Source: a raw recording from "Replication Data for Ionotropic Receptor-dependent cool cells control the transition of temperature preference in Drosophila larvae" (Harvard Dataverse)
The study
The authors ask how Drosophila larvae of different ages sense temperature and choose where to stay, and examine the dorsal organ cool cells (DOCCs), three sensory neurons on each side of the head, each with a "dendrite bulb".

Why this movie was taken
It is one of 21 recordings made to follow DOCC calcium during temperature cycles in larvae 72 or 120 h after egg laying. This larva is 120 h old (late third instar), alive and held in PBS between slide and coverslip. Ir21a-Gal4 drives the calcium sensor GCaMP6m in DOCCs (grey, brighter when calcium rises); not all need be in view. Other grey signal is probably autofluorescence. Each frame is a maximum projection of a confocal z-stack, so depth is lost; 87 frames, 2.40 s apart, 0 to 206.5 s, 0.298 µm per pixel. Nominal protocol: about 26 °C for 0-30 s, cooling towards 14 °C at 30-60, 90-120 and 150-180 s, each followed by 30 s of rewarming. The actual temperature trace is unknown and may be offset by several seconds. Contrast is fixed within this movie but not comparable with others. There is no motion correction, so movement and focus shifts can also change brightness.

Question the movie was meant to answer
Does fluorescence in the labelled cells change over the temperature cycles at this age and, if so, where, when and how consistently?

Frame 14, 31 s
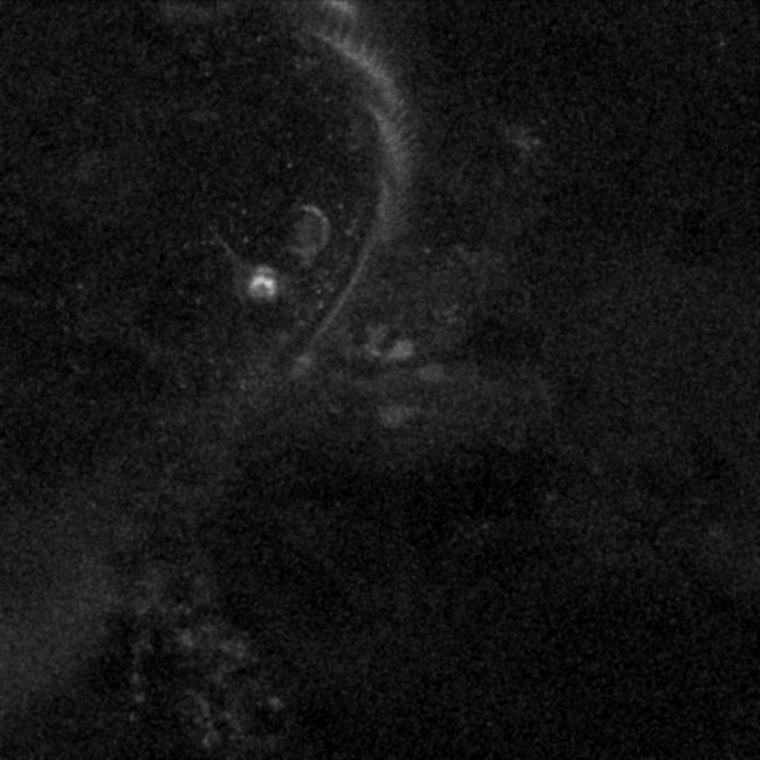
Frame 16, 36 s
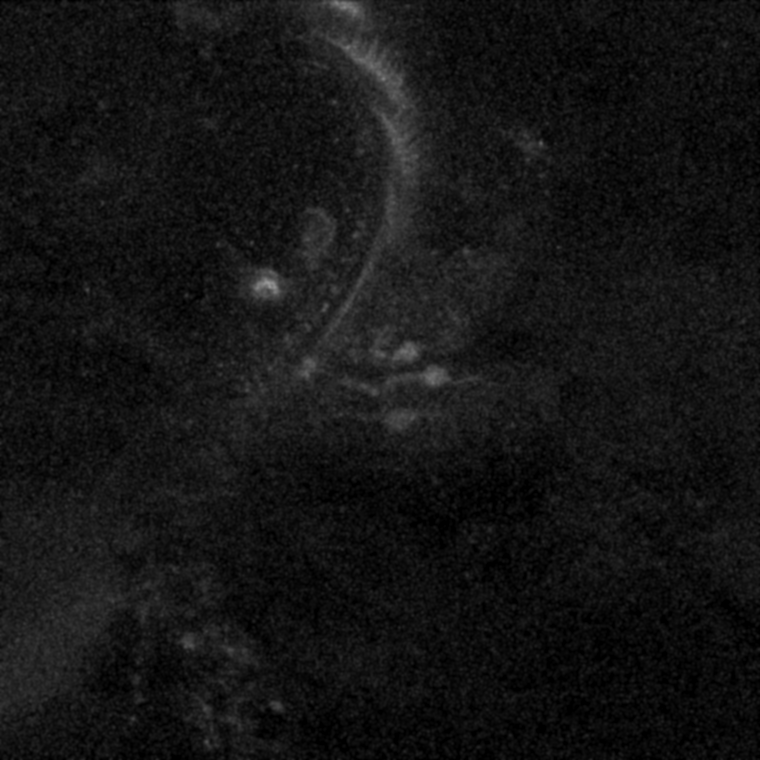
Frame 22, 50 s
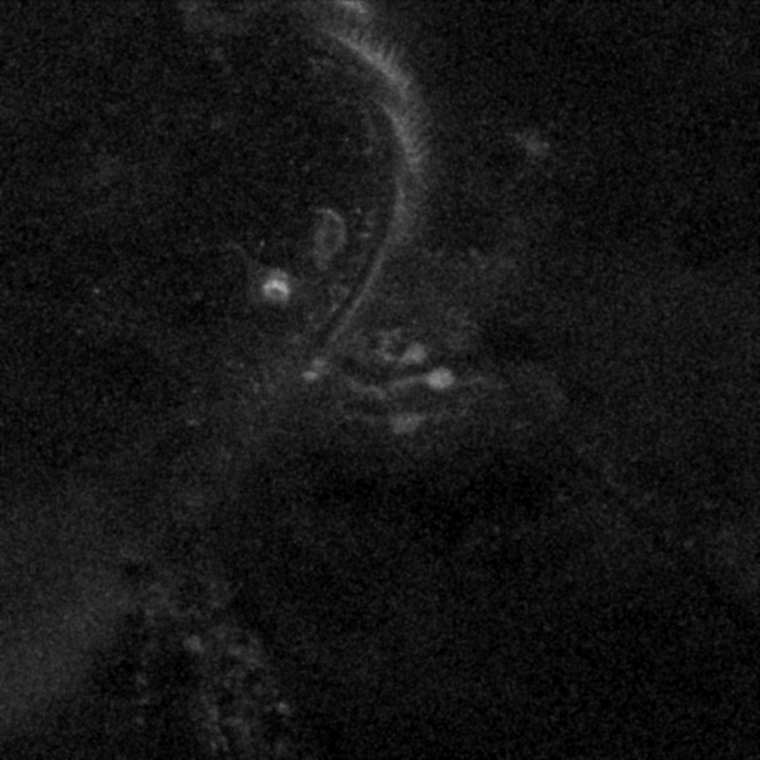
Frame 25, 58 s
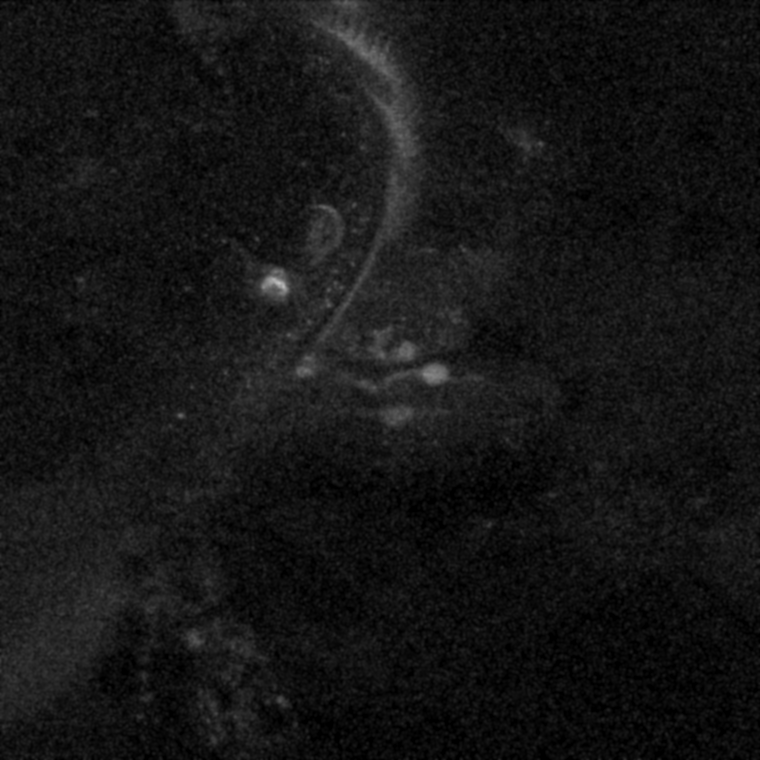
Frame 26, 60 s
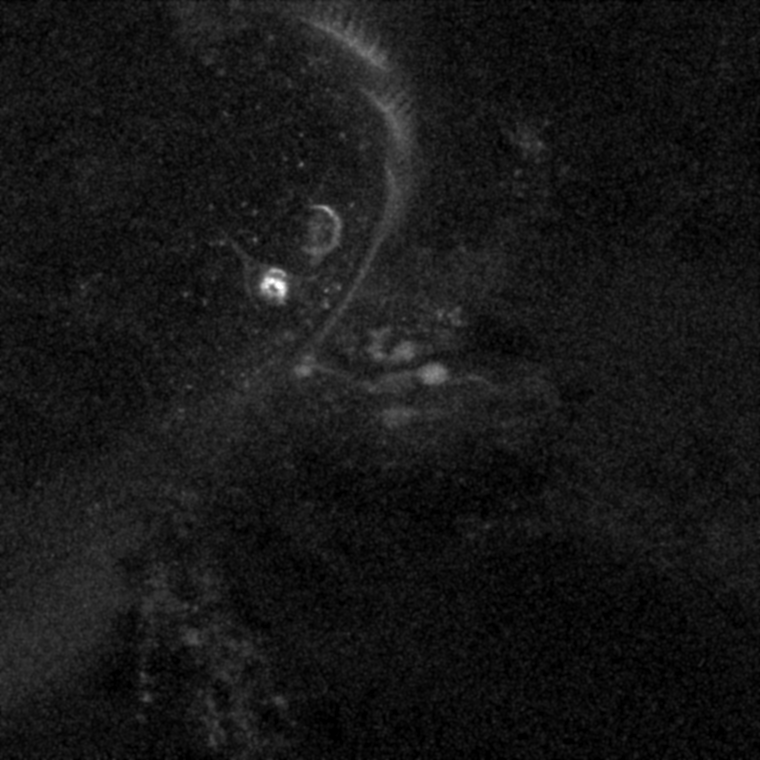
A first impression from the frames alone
Calcium onset lags further behind each cooling switch, while the focus jump stays on time. The notes put the rise about 4, 11 and 14 s after the three nominal cooling onsets. The abrupt focus jump falls at 31, 91 and 151 s, very regularly. If that jump is caused by the temperature controller, it acts as an internal time stamp, so a drifting switch time cannot explain the growing delay. What remains is slower cooling at the tissue, a changed starting temperature, or a cell that needs more cooling after earlier exposure (adaptation or a shifted threshold). Lower later peaks would fit either, though slow focus drift also lowers them.

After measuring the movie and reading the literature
Cool cells switch on later each cooling cycle
In five measured fly larvae cooled three times in a row, cool-sensing neurons lit up later after each cooling step, probably because the cooling device left the animal warmer each cycle, although no temperature record was available to prove it.

No temperature record from the larva was available, so the test that would settle the cause was not run. What can be seen is the delay itself.

The clearest cool cell responds to all three coolings but starts later each time: half-rise comes 5.7, 11.6 and 15.7 s after the nominal switch, with noise moving these by only 0.2-0.3 s. The optical jump stays punctual, at frames 13-14, 38-39 and 63-64. A nearby bright cell changes far less than the soma, though its depth is unknown and it does brighten a little in the cold. The first reader's observation holds.

It repeats. In nine of nine traces from five movies (three larvae at 120 h, two at 72 h) onset lag grows at both steps, on average 3.8, 10.6 and 16.8 s per movie. A sixth movie, scored by eye, shows a smaller growth. The period of brightness also shortens in nine of nine traces at a fixed level. Whether offset itself comes earlier is less firm: seven of nine traces at a fixed level, six of nine at half of each cycle's own peak, with both main-movie cells failing the latter.

Cells in one recording share much the same added delay, while recordings differ. That points to a cause common to the whole preparation or animal. The apparatus offers one: a Peltier on the slide with a small heat sink. The same laboratory later wrote that this protocol starts at room temperature and rewarms to 26-28 C, although the source paper says 26 C. In seven of nine traces fluorescence bottoms 4-9 s after the second cooling switch, as if tissue were still warming. A hand-set thermal model needs about 2 C of warm drift per cycle to give both increases. One prediction is met only in part: fluorescence before the third cooling is below its starting level in five of nine traces.

The main rival, a threshold that moves colder after each exposure, would look much the same. The paper's subtle decline in sustained cold is only weak evidence against it. Maximum projection could hide a cell that leaves the stack, but the dim soma stays visible before its late rise and other geometries agree.

The nearest paper opened, PMC9701816, times activation in the first cycle only; the source compares peak ratios of two coolings. I judge a stimulus effect about 75% likely and adaptation 15%. Onset times in these recordings should be read against the thermocouple log, not the nominal clock.

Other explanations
1. Adaptation, or a threshold moving colder after earlier cooling (about 15%). For: it would also give later onset and a shorter window, and a change shared by all cells of one animal fits too; the movies cannot exclude it. Against: growth appears at both ages (two 72 h and three 120 h larvae measured), and the source reports only a subtle decline in 60 s of constant cold (S4 Fig text). That is a different test, at 72 h only, so weak.

2. Focus, z-range or projection (about 5%). For: the plane jumps strongly, a maximum projection loses any cell outside the stack, and the control cell's depth is unknown, so for the main movie alone it is not fully excluded. Against: the soma stays visible though dim before the late rise, the rise follows the jump by up to 16 s, and four other measured movies with different geometry agree.

3. Controller switching drift (about 1%). Against: focus events are 60 s apart to one frame in the main movie and on time in other2.

4. Bleaching, lower signal or threshold choice (about 4%). For: main-movie peaks fall, and earlier offset there depends on threshold. Against: relative, fixed and noise-based thresholds all show growing onset in the main soma; relative half-rise lags grow in all nine traces. other4's soma peak is flat at about 204-219 but may be near display saturation.

The focus jump marks the switch, not the temperature at the neuron: it speaks against rival 3 but cannot separate rival 1 from the favoured explanation.

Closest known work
Nearest: PMC9701816 (opened, passages only): same laboratory, cooler model and three-cycle timing. It measures DOCC time to 50% activation and deactivation, in the first cycle only, and states room temperature for 30 s, then 12-16 C and back to 26-28 C. Left as new: only the cycle-to-cycle growth of the lag and narrowing of the window, probably a property of the stimulus.
PMC11459462 (opened, passages): same cooler, A- and B-type DOCCs, maximum/initial ratios; no cycle-dependent onset in the passages read.
PMC4851551 (opened, passages): DOCC calcium follows sinusoidal 14-20 C cycles; no growing lag in the passages read.
PMC10641456 (opened, keyword passages): cool-cell responses across development with a thermocouple; no cycle-dependent delay in those passages.
PMC10624821 (abstract only): thermosensory projection neurons with ON responses.

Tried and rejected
Tracking of other3 failed, so it was scored by eye. Cuticle displacement and tissue background were tried as thermometers: the first mixes animal movement with thermal shift, the second follows focus in some movies and neighbouring tissue or cells in other5, so neither gives temperature. The relative 20% threshold in the main movie is affected by a small early step in cycle 2. The second main soma's first lag was not used in the per-movie average. The thermal model without drift failed to give the second increase. I had called earlier offset general; the relative-threshold result in a check contradicts that for the main movie, so that claim is narrowed.

